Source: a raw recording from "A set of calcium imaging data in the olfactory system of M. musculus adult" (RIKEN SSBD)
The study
Two-photon GCaMP imaging in living adult mice of olfactory sensory neurons and of mitral/tufted cell dendrites in olfactory bulb glomeruli, under controlled nasal airflow and odor. The collection varies airflow rate, odor, dilution, and periodic versus continuous airflow; each movie is one trial.

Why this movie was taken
It is one octylamine trial (1:100, from the file name) in a tracheotomized mouse, with artificial sniffing at one cycle per 0.6 s (inferred). The indicator is GCaMP3, brighter when calcium rises, in mitral/tufted cells (dendrites in glomeruli, inferred). Both panels show the same 509 x 509 µm field, 1.99 µm per pixel. Left: fluorescence in gray. Right: dF/F against the mean of 48-53 s, blurred by 4 µm; black no change, red +30%, yellow +80%, white +150% or more (clipped), blue -25%, cyan -50%. There are 88 frames, 0.429 s apart, as 3-frame running means, covering 39.9 to 77.3 s of an 81 s recording. Stimulus times were not recorded; onset near 55 s is inferred from other trials of the series, and the offset is not given. Motion and bleaching are uncorrected. The scan cannot resolve sniffs; fast flicker or banding may be aliasing.

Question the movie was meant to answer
Does fluorescence change across the field around the octylamine presentation and, if so, where, when, in which direction and for how long?

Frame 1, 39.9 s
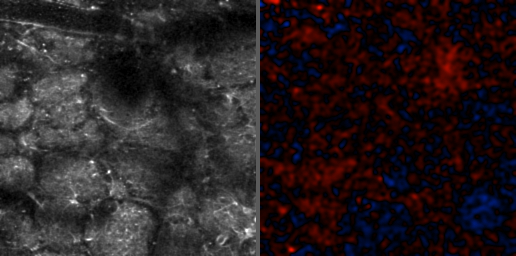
The olfactory bulb is in its pre-odor state, with mitral/tufted dendrites showing only weak, uneven ongoing activity. Each rounded patch of neuropil, roughly 60-130 µm across, is a glomerulus, where sensory axons expressing one receptor type release glutamate onto the apical dendritic tufts of its mitral and tufted cells. GCaMP3 fills these tufts and some fine processes and bright spots at their borders, probably dendrites and tufted cell bodies; the dark bands and patch are probably blood vessels and their shadows.

Because the trachea bypasses the nose, the experimenter sets nasal airflow. Artificial sniffs can themselves drive sensory neurons: in other work, airflow alone activated sensory axons in about half of all glomeruli (PMC13116878), so this baseline need not be silent. Octylamine, an amine, should engage a subset of glomeruli, while periglomerular and short-axon cells could inhibit others.

Compared with the 48-53 s reference, calcium is now about 10% higher in one glomerulus-sized region on the side opposite the largest bright glomeruli, slightly higher in a large glomerulus on their side, and slightly lower in a round, fibrous glomerulus about 90 µm wide near the largest one. That compartment-like pattern suggests glomerulus-specific differences in spontaneous or airflow-driven activity, although slight focus shift or bleaching could contribute. A single moment cannot separate slow drift from quick fluctuation. The fine speckle elsewhere is mostly detector noise.

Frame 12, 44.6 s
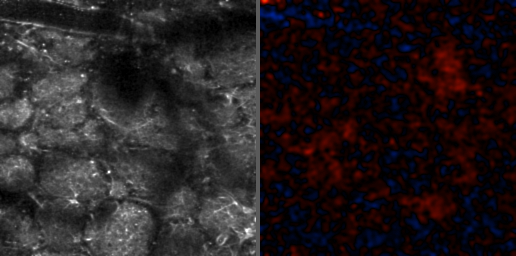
Before the odor, individual glomeruli are flickering at different moments, a sign of weak ongoing activity with no shared response. The round compartment that was low at 39.9 s is back near reference by 40.8 s, while the largest bright glomerulus rises briefly to about 7%, returns to baseline, and rises faintly again around 43.8 s. A large glomerulus beside it is raised around 41.6-42.0 s. The region raised earlier fades and returns by 44.6 s, joined by a small, dim glomerulus beside the largest one. These reversals take only a second or two, so bleaching cannot explain them. A calcium pulse at every 0.6 s sniff, sampled every 0.43 s, would appear as a slow 1.5 s beat, so the repeated rises of the largest glomerulus could be ordinary sniff-locked activity rather than separate bursts.

The clearest event is a rise in a compact patch about 35-40 µm across, wedged between larger glomeruli, strongest at 42.5-42.9 s and nearly gone by 43.8 s. Its sharp confinement and lack of a repeat suggest that one small glomerulus's tufts fired together, probably in a spontaneous burst of glutamate input amplified by dendritic coupling.

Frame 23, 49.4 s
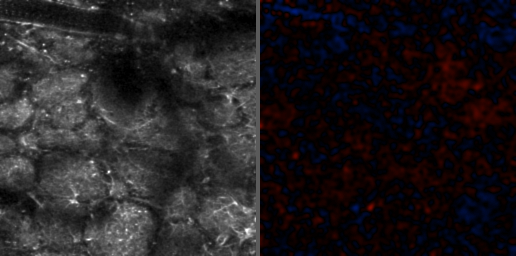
Mitral/tufted tufts are still in their pre-odor regime, with single glomeruli brightening briefly at different times. The regions raised at 44.6 s fade over the next seconds and are gone by 46.8 s. At 46.8 s calcium then rises by about 6% across the largest bright glomerulus and stops at its border, but it is back at reference by 47.6 s, when a bright glomerulus at the field edge beyond the dark patch is modestly raised instead, until 48.1 s.

Filling one whole compartment suggests its tufts were depolarized together by shared sensory input. The largest glomerulus has now brightened at 40.8, 43.8 and 46.8 s, which are whole multiples of the 1.5 s beat expected when 0.6 s sniffs are sampled every 0.43 s. Airflow-driven calcium at every sniff, seen through this slow sampling, is therefore a better explanation for its recurrence than separate spontaneous bursts, if the inferred sniff rate is right.

Activity is near reference at 48.5 s, partly because the reference window has begun. By 49.4 s the often-raised region is weakly up again with its neighbor, while the fibrous glomerulus beside the small dim one dips slightly, which is within baseline flicker.

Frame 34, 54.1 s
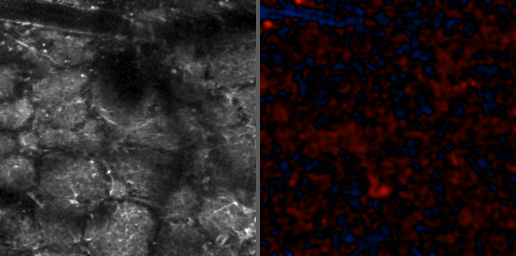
The bulb is still in its pre-odor state, but one small glomerulus now raises its calcium for longer than a flicker. The compact patch wedged between larger glomeruli, next to the largest bright one, is faintly raised at 51.9-52.4 s, clearer at 53.2 s and strongest, about 10%, at 54.1 s. This is the same compartment that burst at 42.5 s. A climb over about 2 s suggests repeated sensory input, with calcium summating in its tufts, though the running mean smooths the onset.

Elsewhere, tufts sit at or slightly below reference at 50.2-51.1 s, as expected inside the reference window. A small spot among fine processes beside the dark band rises at 52.8-53.2 s and weakens by 54.1 s. The often-raised region on the other side flares again to about 7% at 53.6 s, and at 53.6-54.1 s the row of glomeruli beyond the small patch is faintly up. These could reflect airflow-driven input or, less likely, early odor arrival. The tissue moves sideways by far less than a micrometer here, so lateral motion does not explain them, though a small focus shift remains possible. No clear odor response has begun.

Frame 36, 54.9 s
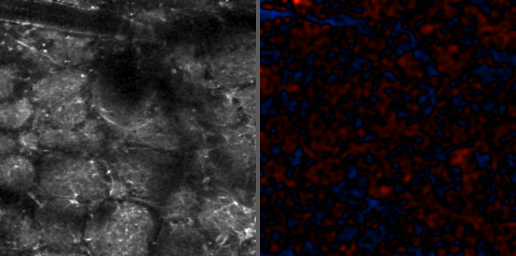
The mitral/tufted tufts are still in their pre-odor regime at the inferred odor onset, and the small wedged glomerulus is letting its calcium fall. It fades from its 54.1 s peak through 54.5 s and is now only weakly raised, mainly in one spot. That decline argues against its rise being the start of a sustained octylamine response; more likely a brief burst of sensory input ended and the tufts cleared their calcium, with GCaMP3 decay and the running mean stretching the fall.

The row of glomeruli beyond it also returns toward reference, so its faint rise was transient and is not evidence of early odor arrival. The small spot of fine processes beside the dark band, already raised at 53 s, brightens modestly again, which looks like more baseline flicker. Across this whole baseline, several glomeruli, including the largest and the fibrous one near it, fluctuate most strongly at the 1.5 s beat expected from sampling 0.6 s sniffs at this frame rate. Airflow-driven, sniff-locked input is therefore probably a main source of their ongoing activity.

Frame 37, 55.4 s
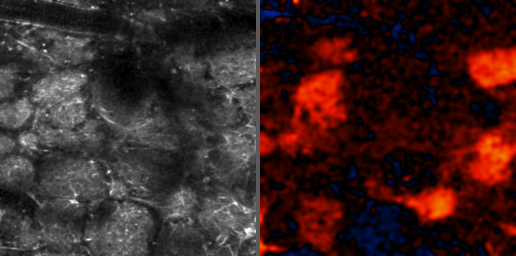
The octylamine response has begun: several separate glomeruli raise their dendritic calcium together, within one frame interval, unlike the weak flicker before. The strongest rises, roughly 30-45%, fill two glomeruli at the far margin of the field and the small, dim glomerulus beside the largest one. A glomerulus on the other side of the dark patch follows closely at about 25%, and several others rise more weakly, including a small compartment at the field edge beyond it. Sharp borders and inactive neighbors fit odor-selective receptor input: sensory axons release glutamate, and dendritic coupling and tufted cell drive spread excitation through each compartment. The running mean dilutes this first step, so real onset may be slightly later and steeper.

A thin active strip runs from the small dim glomerulus along the largest one's border to the wedged patch that burst before, probably a tufted or mitral dendrite carrying calcium.

The largest glomerulus dips across its whole compartment. Lateral inhibition through short-axon and periglomerular cells, or a loss of its ongoing airflow-driven input, is plausible, but the dip is still only about 3%, small enough to be baseline flicker.

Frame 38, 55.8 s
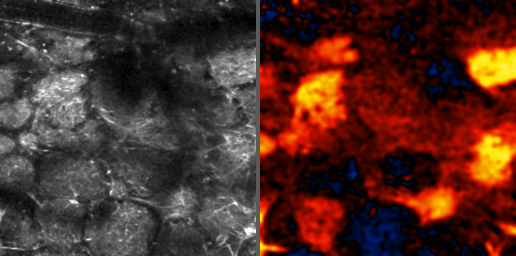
The octylamine response is deepening in the same glomeruli rather than spreading to new large ones. The rise about doubles in the two glomeruli at the far margin and in the one across the dark patch, to roughly 50-75% above reference on average and 70-90% in their brightest parts. The small dim glomerulus beside the largest one, among the leaders at 55.4 s, gains much less, so its strongest input may already be passing. Repeated odor-driven glutamate release probably lets calcium summate in the other tufts, though the running mean would also turn a sharp step into such a ramp.

The glomerulus across the dark patch is strongest in one half, and small pockets within it stay quiet, perhaps cell bodies or vessels. A small compartment at the field edge beyond it has also climbed, to about 50%.

A weak, diffuse rise of about 15% now fills the central neuropil; this could be the start of a slower local response, deeper out-of-focus dendrites or scattered light. The largest glomerulus stays below reference, and tissue next to the strongly active far-margin glomerulus now dips too. The dips are only a few percent, and either lateral inhibition or a loss of ongoing input could produce them.

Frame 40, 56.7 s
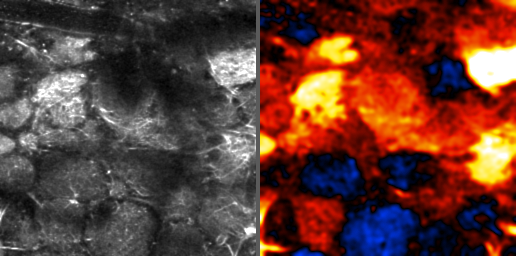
The octylamine response is splitting into sustained excitation, brief excitation and suppression. Calcium keeps building in the tufts of the two far-margin glomeruli, one now past the 150% ceiling, and in those across the dark patch, which reach about 90%; the small compartment at the field edge beyond them passes 100%. This is consistent with continuing sensory glutamate release.

The small dim glomerulus beside the largest one instead collapses from about 45% to near 15% between 56.2 and 56.7 s. Its brief plateau is what the running mean would make of one short burst, lasting a single frame or two. Inhibition may have cut it short, its sensory input may adapt quickly, or it may have been another spontaneous burst.

Calcium now falls across the largest glomerulus, by about 13%, and by about 5% in several others. These dips deepen steadily and follow compartment borders, so they are a true suppression rather than flicker. Lateral inhibition is plausible, but so is lost airflow-driven input: in another study such dips nearly always came with a fall in glutamate reaching the same tufts (PMC8059884).

The central rise reaches about 40-50%, with a sharp edge and brightening fibers, so in-focus dendrites contribute, not just scattered light.

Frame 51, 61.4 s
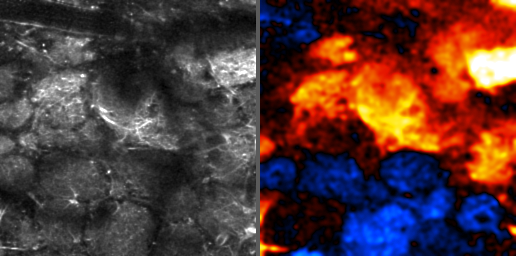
The octylamine response is changing hands: early glomeruli are fading while slower ones strengthen. Calcium in the tufts across the dark patch falls steadily from about 80-90% to 40-55% above reference, and one far-margin glomerulus halves from about 105% to 55%; its partner stays largely at the 150% ceiling, hiding its peak. The small compartment at the field edge beyond the dark patch drops from over 100% to about 40%. Sensory adaptation, presynaptic inhibition of axon terminals or falling odor input could explain this, as offset is unknown.

The core of the central compartment instead climbs over about 4 s to roughly 65%. Its rise as its neighbors fade argues against scattered light as the main cause. The dipping tissue beside the strongest glomerulus returns to reference by 57.5 s and climbs to about 40% by 60 s, so slow excitation overtakes early suppression, perhaps through weaker or facilitating receptor input.

Suppression deepens to about 20-25% in the largest glomerulus, to about 10% in several neighbors, and recruits another at the field edge on the same side. Sustained lateral inhibition or reduced tonic input could hold it there; bleaching would not follow these borders.

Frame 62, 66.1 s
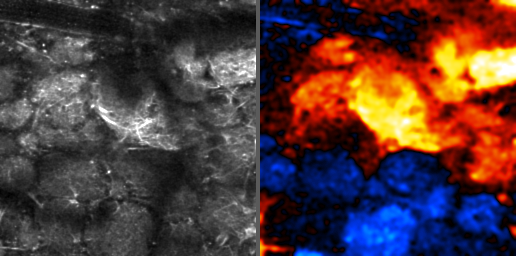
The late phase of the octylamine response is now dominant: slow glomeruli keep gaining calcium while the early ones fade. The core of the central compartment climbs steadily to about 85-105%, and the tissue beside the strongest glomerulus, suppressed at first, climbs from about 45% to 70-75% between 62 and 66 s. A small compartment of fibrous tissue between the two far-margin glomeruli also starts to climb around 63 s, from about 15% to 35-40%. Meanwhile, tufts across the dark patch slip to about 40%, as does the second far-margin glomerulus. The strongest one drops just below the 150% ceiling in places.

These opposite trends rule out a uniform loss of odor as the sole explanation. Slowly facilitating glutamate input, known from other bulbs (PMC8059884), or waning local inhibition probably drives the climbers, while sensory adaptation or presynaptic inhibition weakens the early ones.

Suppression holds in the largest glomerulus at about 25%, without rebound. Its 1.5 s beat, the likely trace of airflow-driven sniff responses, is now far weaker than before the odor, while the strongest excited glomerulus beats more strongly. The suppressed tufts therefore seem to have lost much of that drive, through inhibition or through loss of their sensory input. Suppression has also widened: a compartment at the tissue edge, still raised at 61.4 s, is below reference by 66.1 s.

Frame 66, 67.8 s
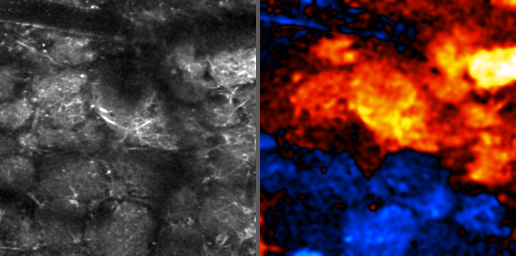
The late excitation has turned over: the mitral/tufted tufts that were still gaining calcium are now losing it. The central core holds at about 80-85% until roughly 67.0 s, dims slightly by 67.4 s and drops to about 60% at 67.8 s. The tissue beside the strongest glomerulus falls over the same last steps, from about 75% to 50%.

Two slow responders turning together suggests a shared loss of drive. Odor offset is a good candidate, with GCaMP3 decay and the running mean softening the fall, but falling airflow or renewed inhibition would look similar. The early responders do not join in: tufts across the dark patch and the second far-margin glomerulus stay near 30-45%, some even ticking up by a few percent at 67.4-67.8 s, the small compartment between the far-margin glomeruli climbs on to about 50%, and the strongest remains near the ceiling, which may hide a small decline. Offset is therefore not yet established.

Suppression persists in the largest glomerulus at about 20%, only slightly eased from its 25% trough, so inhibition or lost tonic input probably outlasts this first decline in excitation.

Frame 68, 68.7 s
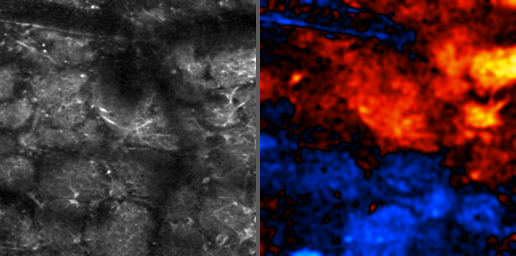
Most of the octylamine excitation is now falling, in late responders first and then in early ones about half a second to a second behind them. In under a second, calcium in the central core falls from about 60% to 30% above reference, and the glomeruli across the dark patch drop from 30-45% to about 10-15%. The far-margin glomeruli follow: the strongest leaves the 150% ceiling for about 65% on average, and its partner falls from about 40% to 15%. This nearly shared fall makes odor offset a likely cause, with sensory glutamate release stopping and calcium being cleared; a drop in airflow would look similar.

The small compartment between the far-margin glomeruli does the opposite. It simply continues the climb it began around 63 s, from about 50% to 60%, as its branching processes brighten. Because it was rising well before the others fell, release from inhibition at odor offset cannot have started it; slowly facilitating receptor input or waning inhibition during the odor fits better.

The largest glomerulus stays about 20% below reference without rebound, so its suppression outlasts most of the fall in excitation, probably through lingering inhibition or slow recovery of tonic input.

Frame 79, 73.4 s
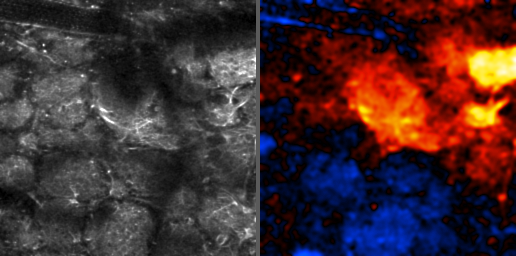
The octylamine response is not simply ending: a subset of glomeruli regains calcium while suppression lifts elsewhere. The central core rebounds from about 30% to 45-50% above reference by 70.4 s, then holds almost level. The strongest glomerulus dips further, to about 55% at 69.1 s, then climbs back to about 90-95% by 71.7 s. The small branching compartment beside it finishes its long climb at about 90% at 71.7 s and eases slightly. The tissue beside the strongest glomerulus peaks again near 40% and declines. The glomeruli across the dark patch and the second far-margin one fall on to within about 10% of reference by 69.5 s and barely recover.

Selective recovery argues against a general return of odor or airflow. Octylamine lingering in the mucus could keep certain receptors active, or offset could release these tufts from lateral inhibition; persistent firing in coupled mitral/tufted cells is also possible. The movie does not separate these.

Relief of inhibition would fit the suppressed side too: the glomerulus with fine fibers returns nearly to reference by 72.6-73.4 s, and the largest one eases to about 14% below. Returning tonic input could do the same.

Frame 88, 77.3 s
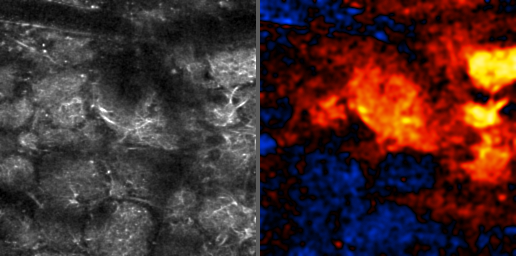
Calcium is rising again in two compartments while suppression lifts, so the bulb has not returned to baseline more than 20 s after the response began. The far-margin glomerulus next to the branching compartment, the strongest one's early partner, climbs from about 20% to 40-45% above reference, mostly between 74.7 and 76.4 s. A small glomerulus across the dark patch climbs over the same seconds from about 15% to 35%.

Their shared timing suggests renewed drive to certain receptor channels, probably from lingering odor, recovery from adaptation or waning lateral inhibition. The central core stays near 45%, and the strongest and branching glomeruli near 75-100%, so a uniform increase in airflow or odor is unlikely. The strongest glomerulus still shows the faint 1.5 s beat expected from undersampled sniffs, which suggests that airflow has continued since the fall at 68 s.

Suppression shallows to roughly 8-10% in the largest glomerulus, and two formerly suppressed neighbors, the small dim one and the fibrous one, now overshoot to about 7-10% above reference. Fading inhibition fits these trends, as would returning airflow-driven input. Odor offset is still unproven.

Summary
Each glomerulus collects sensory axons carrying one receptor type, and GCaMP3 in mitral/tufted tufts reports the balance of that input, dendritic excitation and local inhibition. From 39.9 to 54.9 s, glomeruli flickered weakly. In several, including the largest, the flicker is strongest at the 1.5 s beat expected from undersampled sniffs, so it is probably airflow-driven; one small wedged glomerulus burst separately. At 55.4 s, several separate glomeruli gained calcium together, and by 56.7 s the strongest exceeded +150%.

The largest glomerulus and others fell below reference over the next seconds, through lateral inhibition or lost airflow-driven input. Between 57 and 66 s, early responders across the dark patch faded while the core of the central compartment climbed to about +85-105%. Excitation fell widely at 67.8-68.7 s, late responders first, perhaps at odor offset. The central compartment and the strongest glomerulus then partly rebounded, and a small branching compartment, rising since about 63 s, reached about +90% at 71.7 s. At 77.3 s several compartments were still raised, while suppression had shallowed to about 8-10% in the largest glomerulus.

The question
Yes: fluorescence changes around the inferred presentation, in both directions and by glomerulus. Increases begin at 55.4 s in the far-margin glomeruli and those across the dark patch, joined more slowly by the central compartment. Decreases occupy the largest glomerulus, reaching about 25%, and neighbors on its side, mostly 10-15%. Some changes fade within seconds; others last to the final frame, over 20 s later.

The movie answers where and in which direction clearly, but when and how long only partly. Stimulus times are missing, the running mean blurs onset, and recovery is not captured. It is one trial without a blank, so odor specificity is inferred. Lateral movement is too small to explain the pattern. Compare 54.1, 56.7, 67.8 and 77.3 s.

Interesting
1. Some glomeruli reverse sign. Tissue beside the strongest glomerulus is slightly suppressed at 56.7 s but about +50% at 67.8 s, while a small compartment at the field edge beyond the dark patch goes from over +100% to about -15%. Excitation and suppression may follow different time courses. The reversals are clear, the mechanism is not; imaging axon terminals and tufts together, with local GABA receptor block, would test it.

2. The branching compartment rises slowly from about 63 s, before the others fall, and keeps rising through their fall. That rules out odor offset as its trigger; facilitating receptor input, waning inhibition or lingering odor remain. My confidence in the cause is low; logged odor concentration, varied pulse lengths and repeated trials would separate these.

3. By 67.8 s, suppressed glomeruli form a nearly continuous territory beside the excited one. The largest and its neighbors also lose most of their 1.5 s beat during the odor, while the strongest excited glomerulus gains one, so ongoing airflow-driven activity is probably what is suppressed. Published evidence on the cause is mixed: such dips nearly always accompany a fall in glutamate (PMC8059884), yet they survive block of GABA-B presynaptic inhibition and vanish when ionotropic glutamate receptors are also blocked (PMC8578712). My confidence in the loss of activity is moderate, in lateral inhibition low; blank-air trials, faster imaging and silencing short-axon cells would test it.

